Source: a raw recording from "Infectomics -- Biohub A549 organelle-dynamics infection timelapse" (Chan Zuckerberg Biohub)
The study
Live A549 human lung adenocarcinoma cells carrying fluorescent reporters were imaged in 3D over time on Mantis, a combined label-free and light-sheet microscope. With this marker the archive holds 45 dengue fields (MOI 5, five wells) and 9 uninfected fields (one well). Fields of one well can overlap, so they are not independent replicates.

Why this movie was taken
It is one dengue field, well B4, from a collection on organelle dynamics during infection; it was not picked for what it shows and may be uneventful. Left panel: fluorescence, green = TOMM20 (mitochondria), magenta = pAL40 (viral infection reporter). The record does not describe pAL40's design; from general knowledge, flavivirus sensors of this kind are anchored in the endoplasmic reticulum and move into the nucleus once the viral protease cuts them. Right panel: label-free phase of the same field, one plane. 67 frames, 30 min apart, from 4 h to 37 h after infection (taking the archive's 'hours post perturbation' as the first frame); 0.227 µm per pixel. Fluorescence is a projection that may not span the cells' whole depth, shown at gamma 0.7 with fixed contrast; the brightest parts can saturate. Bleaching, drift and focus are uncorrected.

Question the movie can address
What happens, if anything, to the reporter, the mitochondria and the cells' appearance over this period, and does it differ between cells?

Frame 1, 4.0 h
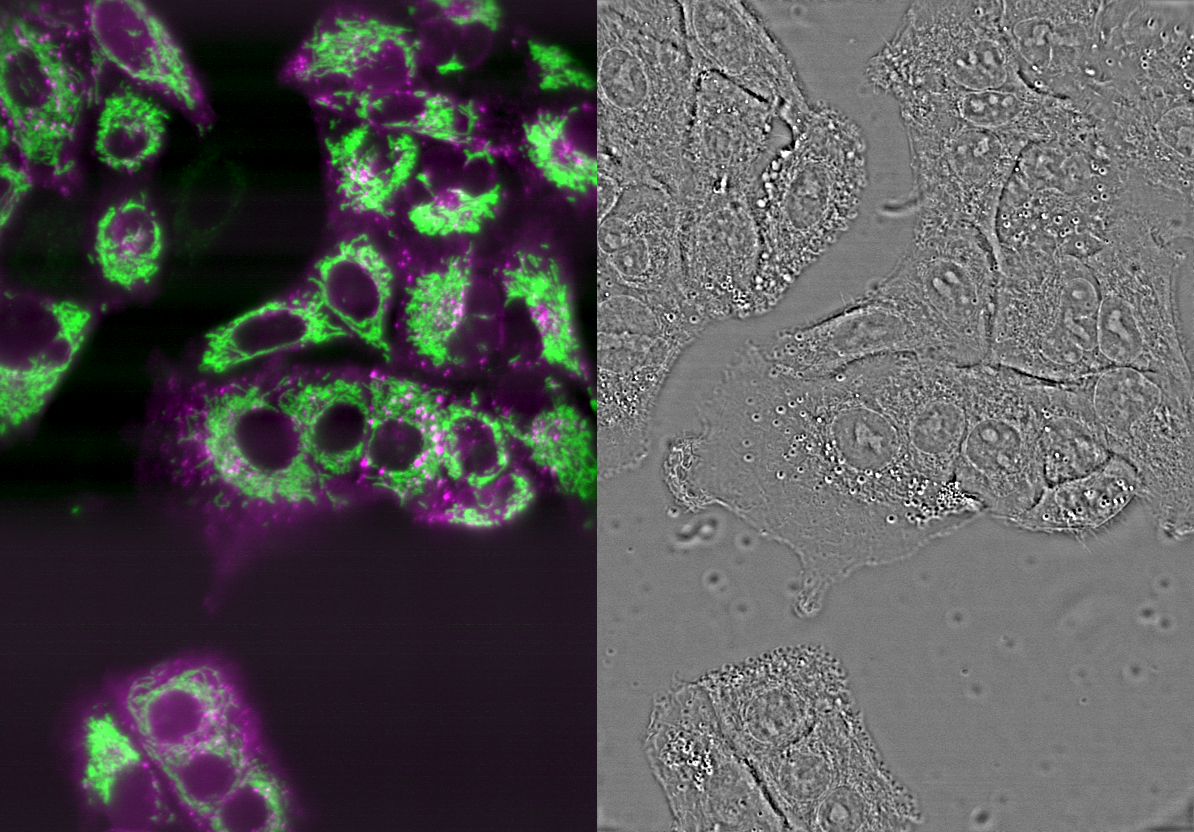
These A549 cells are an epithelial tumour line growing in adherent islands, and the experiment asks how dengue virus remodels them. Dengue enters by endocytosis, its RNA is translated at the endoplasmic reticulum (ER), and its NS2B-NS3 protease cuts the polyprotein there. If pAL40 is the usual ER-anchored sensor, that protease would also release it to enter the nucleus, so nuclear signal would report viral translation rather than mere entry. TOMM20, in the mitochondrial outer membrane, traces a network that fission and fusion keep remodelling. In other work dengue proteins have been reported to alter this balance, with both elongation and fragmentation described.

At 4 h the cells look healthy and show no clear sign of viral protease activity. Most nuclei are darker in pAL40 than the surrounding cytoplasm, where the reporter is diffuse and also gathers in bright puncta, probably endolysosomes or reporter aggregates. The lower island has hazier nuclei, but raised background there makes that unreliable. Mitochondria form dense threads around the nuclei, and one cell's barely detectable TOMM20 suggests uneven reporter expression. Phase shows spread cells with intact nuclei, distinct nucleoli and refractile granules, possibly lipid droplets or vesicles; one cell extends a broad, thin lamella into open space.

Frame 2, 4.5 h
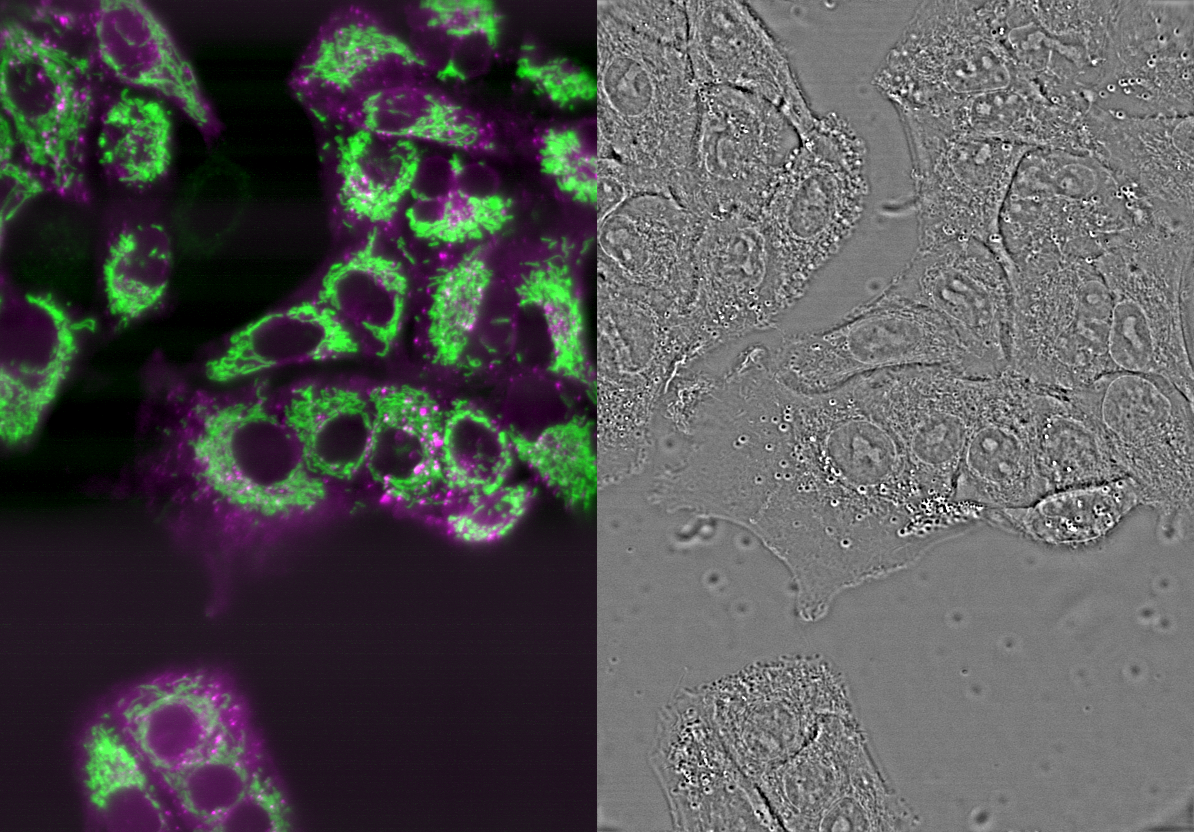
The infection machinery still gives no readable sign. pAL40 stays in the cytoplasm and its puncta, and most nuclei remain dark, so protease activity, if any, is below what this reporter shows. That fits an early stage, when other work finds incoming dengue RNA only beginning to be translated.

What the cells do instead is ordinary epithelial behaviour. The broad lamella pushes across the gap until its edge meets or nearly meets the neighbouring island. Ruffles persist along this margin, probably reflecting actin-driven protrusion and folding back of membrane, while its nucleus and perinuclear mitochondria barely move. At the end of the row beside it, a small granular cell looks more compact and refractile, perhaps retracting.

Mitochondria rearrange within half an hour but mostly remain threadlike and perinuclear. In a few cells they look thicker or clumpier, which could equally come from a slight change in the imaged depth, so this does not establish fragmentation.

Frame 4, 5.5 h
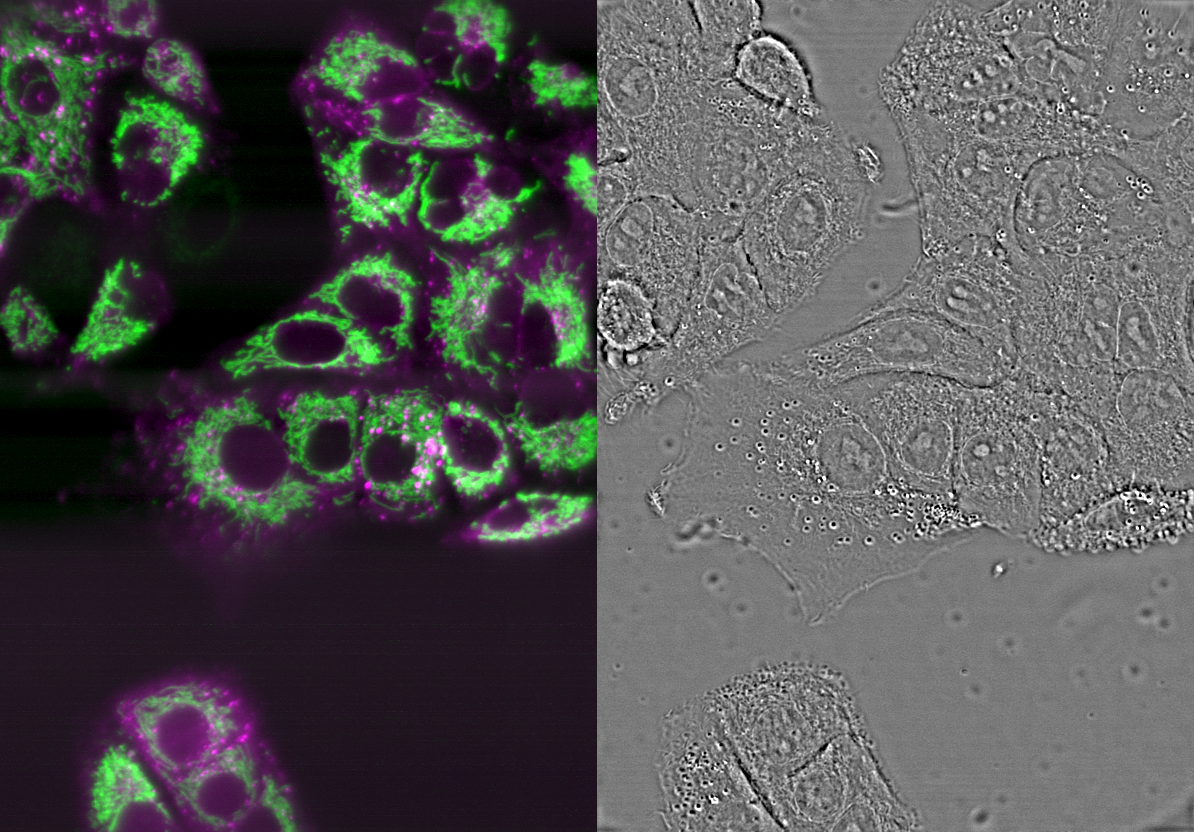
At least two cells in the left-hand island are rounding up. One was stretched out at 4.5 h, narrowed to a body with a trailing tail by 5 h, and is now compact and refractile. The other, at the island's outer edge, has drawn in within the last half hour. Their TOMM20 networks contract into small clusters as the cell bodies shorten. Actomyosin contraction and loosened adhesion probably drive this. Mitotic entry, ordinary retraction or early stress could each explain it, and no condensed chromosomes are visible to decide.

The small granular cell beside the row was not simply retracting, as I suggested: it has elongated and slid along the row's free margin, keeping a knobbly edge. The broad lamella stays spread, and ruffling has quietened along the side facing the neighbouring island.

pAL40 remains cytoplasmic and punctate with no clear nuclear rise, including in the rounding cells, so these shape changes cannot be linked to infection. Mitochondria elsewhere remain threadlike.

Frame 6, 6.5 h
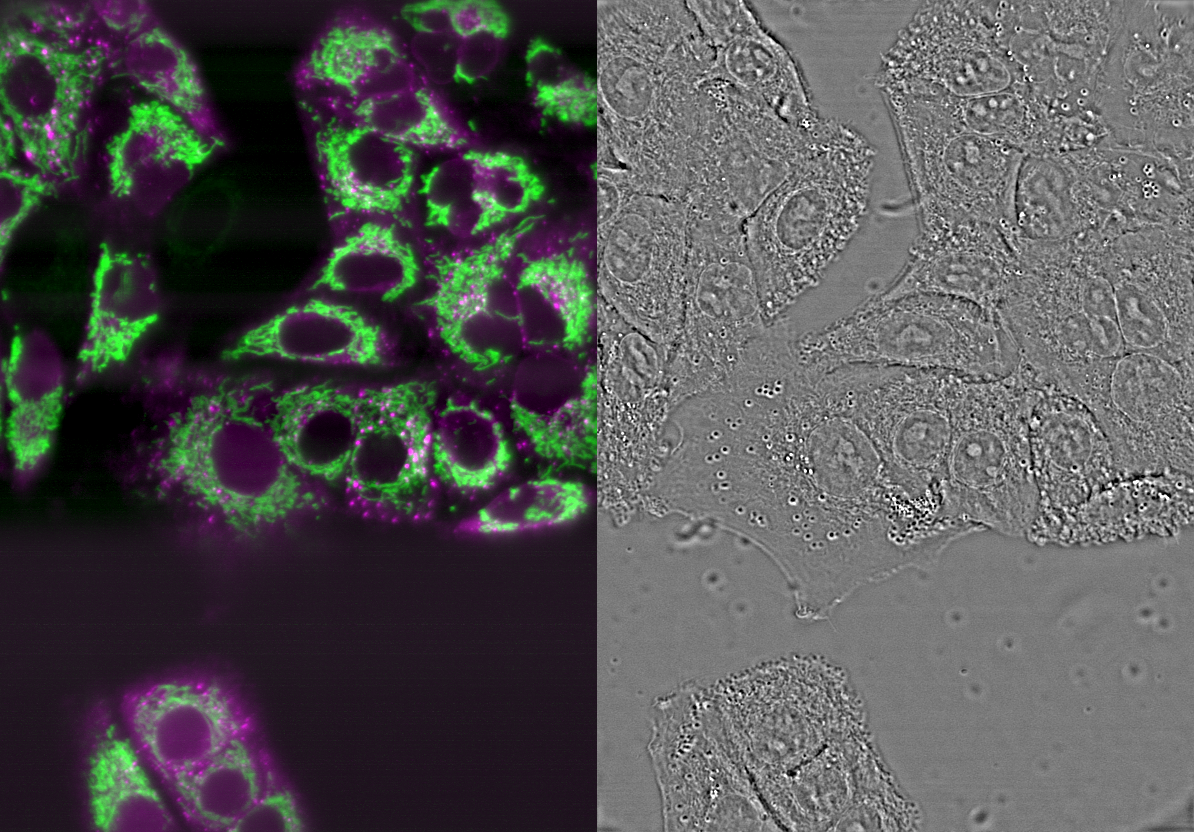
The two rounded cells in the left-hand island have spread again. By 6 h the outer one had lengthened along the island's margin, its mitochondria gathered mainly on one side of the nucleus. The upper one flattened more gradually and now shows an intact nucleus with nucleoli. Neither visibly produced two daughters, so the rounding looks like reversible contraction and re-adhesion, common in motile epithelial cells, rather than division or death.

The outer cell's spreading front now meets the broad lamella, closing the gap there, while the lamella's far tip stays put. Refractile granules cluster more tightly beside the nuclei in the lower row, perhaps through vesicle transport or lipid-droplet gathering.

The outer cell's nucleus carries diffuse pAL40 comparable to its cytoplasm. It was not resolvable while rounded, and the lamella cell has had similar nuclear haze since at least 5.5 h while its neighbours' nuclei are darker. This could be cell-to-cell background, so it does not establish protease activity. Mitochondria remain threadlike.

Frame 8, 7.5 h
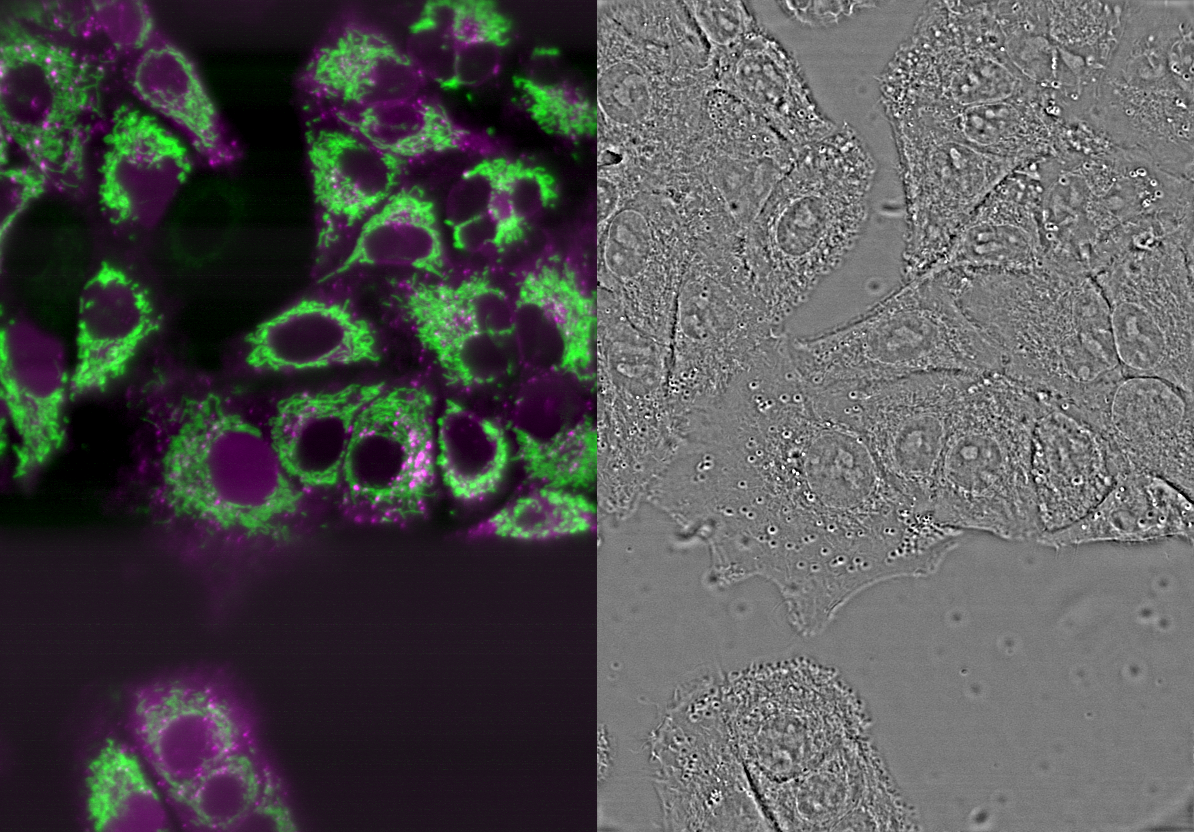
Two cells now give the first hint that the reporter may be responding. The lamella cell's nucleus gains about a third in pAL40 over this hour, extending a slow rise since about 6 h, and stands out from its own cytoplasm, while the two nuclei beside it stay dark. The left-hand island's outer cell, which had rounded and re-spread, brightens in its nucleus by a similar fraction. That is the pattern expected if viral protease is releasing the reporter, and the unchanged dark nuclei argue against a field-wide background shift. But both nuclei were already hazy, the gains are modest, and nuclear thickness or focus could contribute, so they need to keep rising.

The lamella cell remains active at its edge: the tip advances toward the lower island and a second lobe forms beside it. The granule cluster at its base loosens, so the gathering I noted at 6.5 h was transient.

In the right-hand island, a cell pulls its body inward from the gap, leaving a thin tail with mitochondria drawn along it, typical of migration. Mitochondria stay mostly threadlike, including in the lamella cell, so no mitochondrial change accompanies its nuclear signal.

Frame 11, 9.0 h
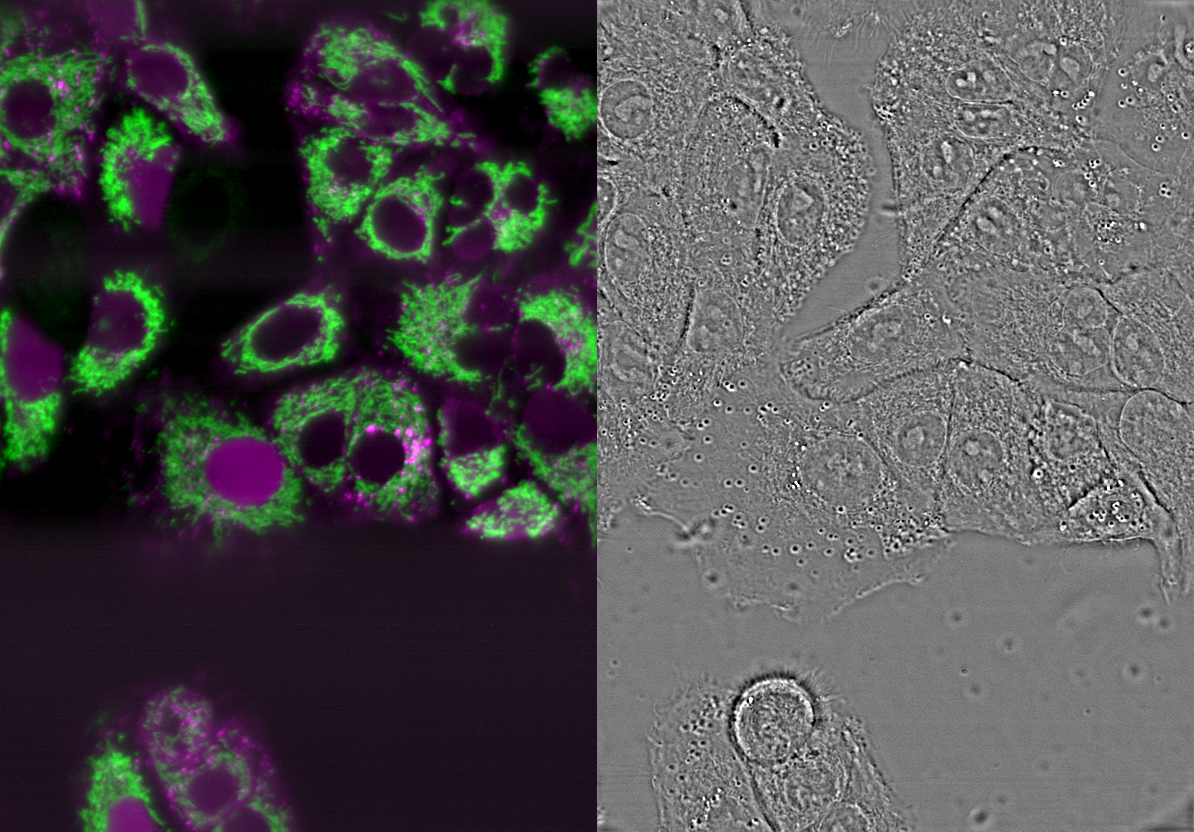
The reporter response strengthens and is no longer confined to one cell. The lamella cell's nuclear pAL40 nearly doubles between 7.5 and 9 h, while the two nuclei beside it stay dark. Two cells of the left-hand island, the outer one and the one beside the nearly TOMM20-negative cell, gain more slowly, by roughly half to three quarters. Sustained accumulation makes protease release more likely than a focus change, and the timing fits other work, where a comparable ER-anchored sensor began entering nuclei about 8 h after dengue infection (PMC9640912). The dark-nucleus neighbour's bright puncta draw into a cluster beside its nucleus without clear nuclear gain, so puncta alone do not report cleavage.

In the lower island, the upper cell abruptly rounds between 8.5 and 9 h, leaving fine retraction fibres, and its mitochondria become scattered clumps. This probably reflects mitotic entry, but no chromosomes are resolved and contraction from stress remains possible.

The lamella withdraws its pointed tip into a broader front. At the row's end, a cell shifts its mitochondria to one side of the nucleus, and its granular neighbour compacts by 8 h, then extends a thin process. Mitochondria in the lamella cell remain a threadlike network.

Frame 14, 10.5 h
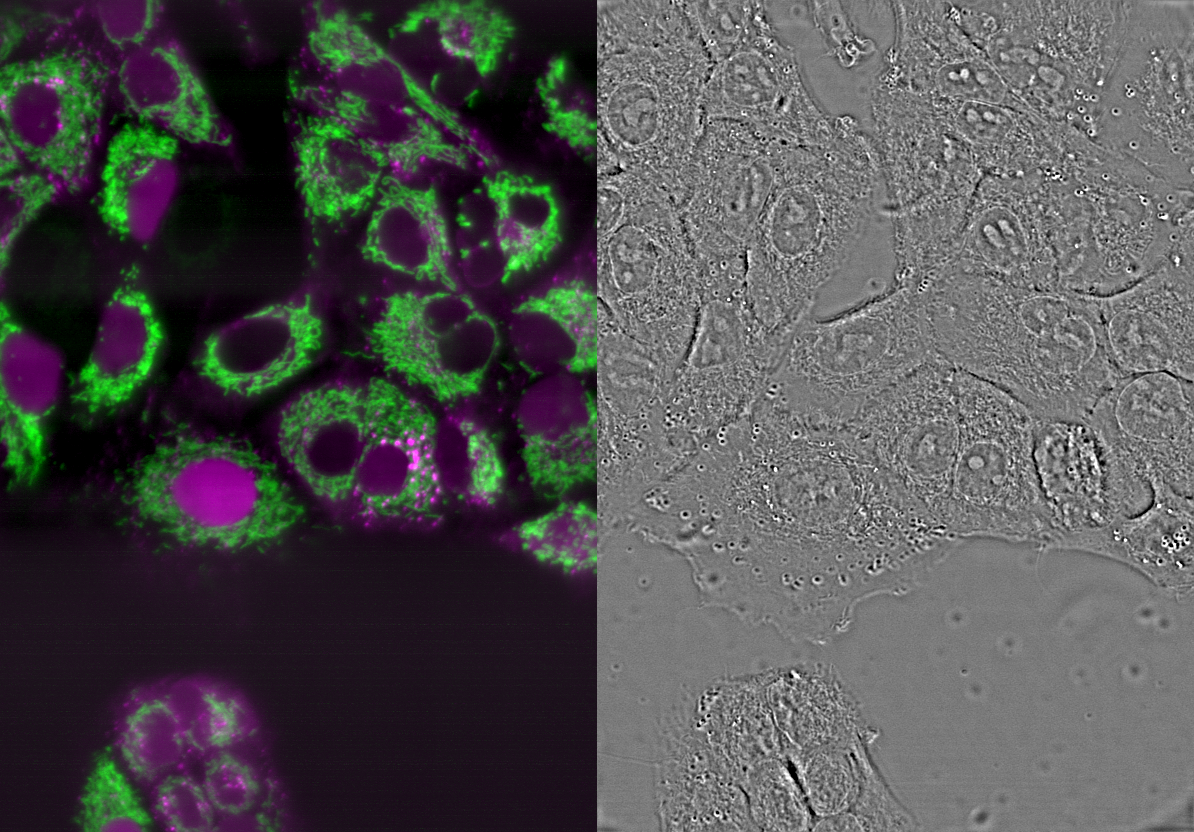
The lower island has been dividing: the cell that rounded by 9 h was in mitosis, since two cells occupy its place at 9.5 h and then flatten. Its neighbour has rounded by then, pinches into two lobes at 10 h, and leaves a daughter pair separated by a cleft at 10.5 h. TOMM20 signal goes to both daughters of each division and gathers again around their nuclei. Exposure to virus has therefore not blocked division here, though these cells' infection status is unknown; their hazy nuclear pAL40 is hard to interpret so soon after mitosis.

The lamella cell keeps accumulating nuclear pAL40, consistent with continuing protease activity, while its mitochondria remain threadlike. Its puncta-rich neighbour, dark until about 9.5 h, now shows a slight nuclear gain while the adjoining nucleus stays darker. This may be a later response, but needs to persist.

The cell beside this pair contracts into a narrow, refractile body, probably from lost adhesion or stress; no division is visible.

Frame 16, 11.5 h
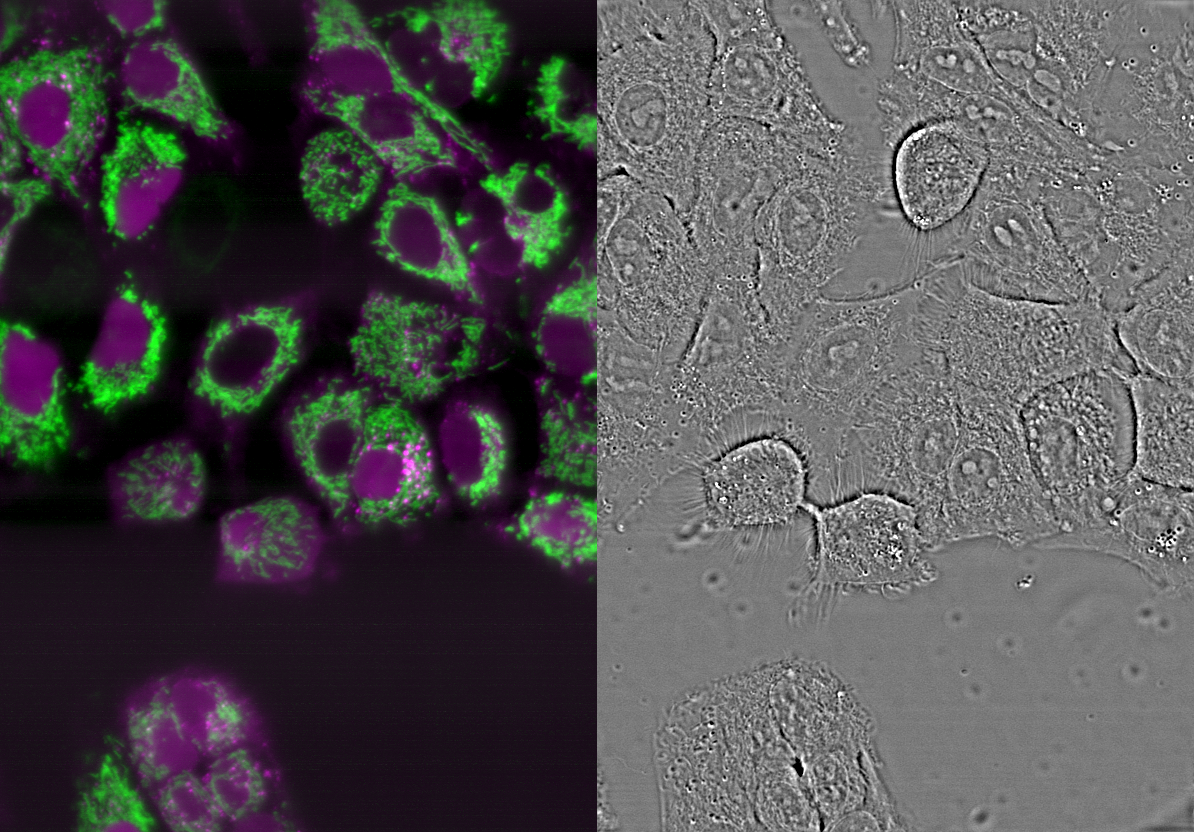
The lamella cell, which has the clearest reporter response, has divided. By 11 h it had retracted its lamella into a rounded body held by retraction fibres, and by 11.5 h two daughters sit joined by a narrow bridge. Its bright nuclear pAL40 vanished as it rounded. Nuclear-envelope breakdown would release this pool into the cytoplasm, so the loss does not mean that protease activity stopped. Whether the daughters re-import the reporter will be informative. Both inherit TOMM20-labelled mitochondria, and if this cell is infected, infection has not blocked its division.

A cell beside the gap abruptly rounds by 11.5 h, its mitochondria dispersing into short pieces, probably mitotic entry. In the cell with a lobed nucleus, mitochondria now occupy much of the former nuclear area, which might also reflect envelope breakdown.

The puncta-rich cell keeps its nuclear gain while its neighbour stays darker, strengthening the case for a later response. The narrow refractile cell has re-spread, so its contraction was reversible.

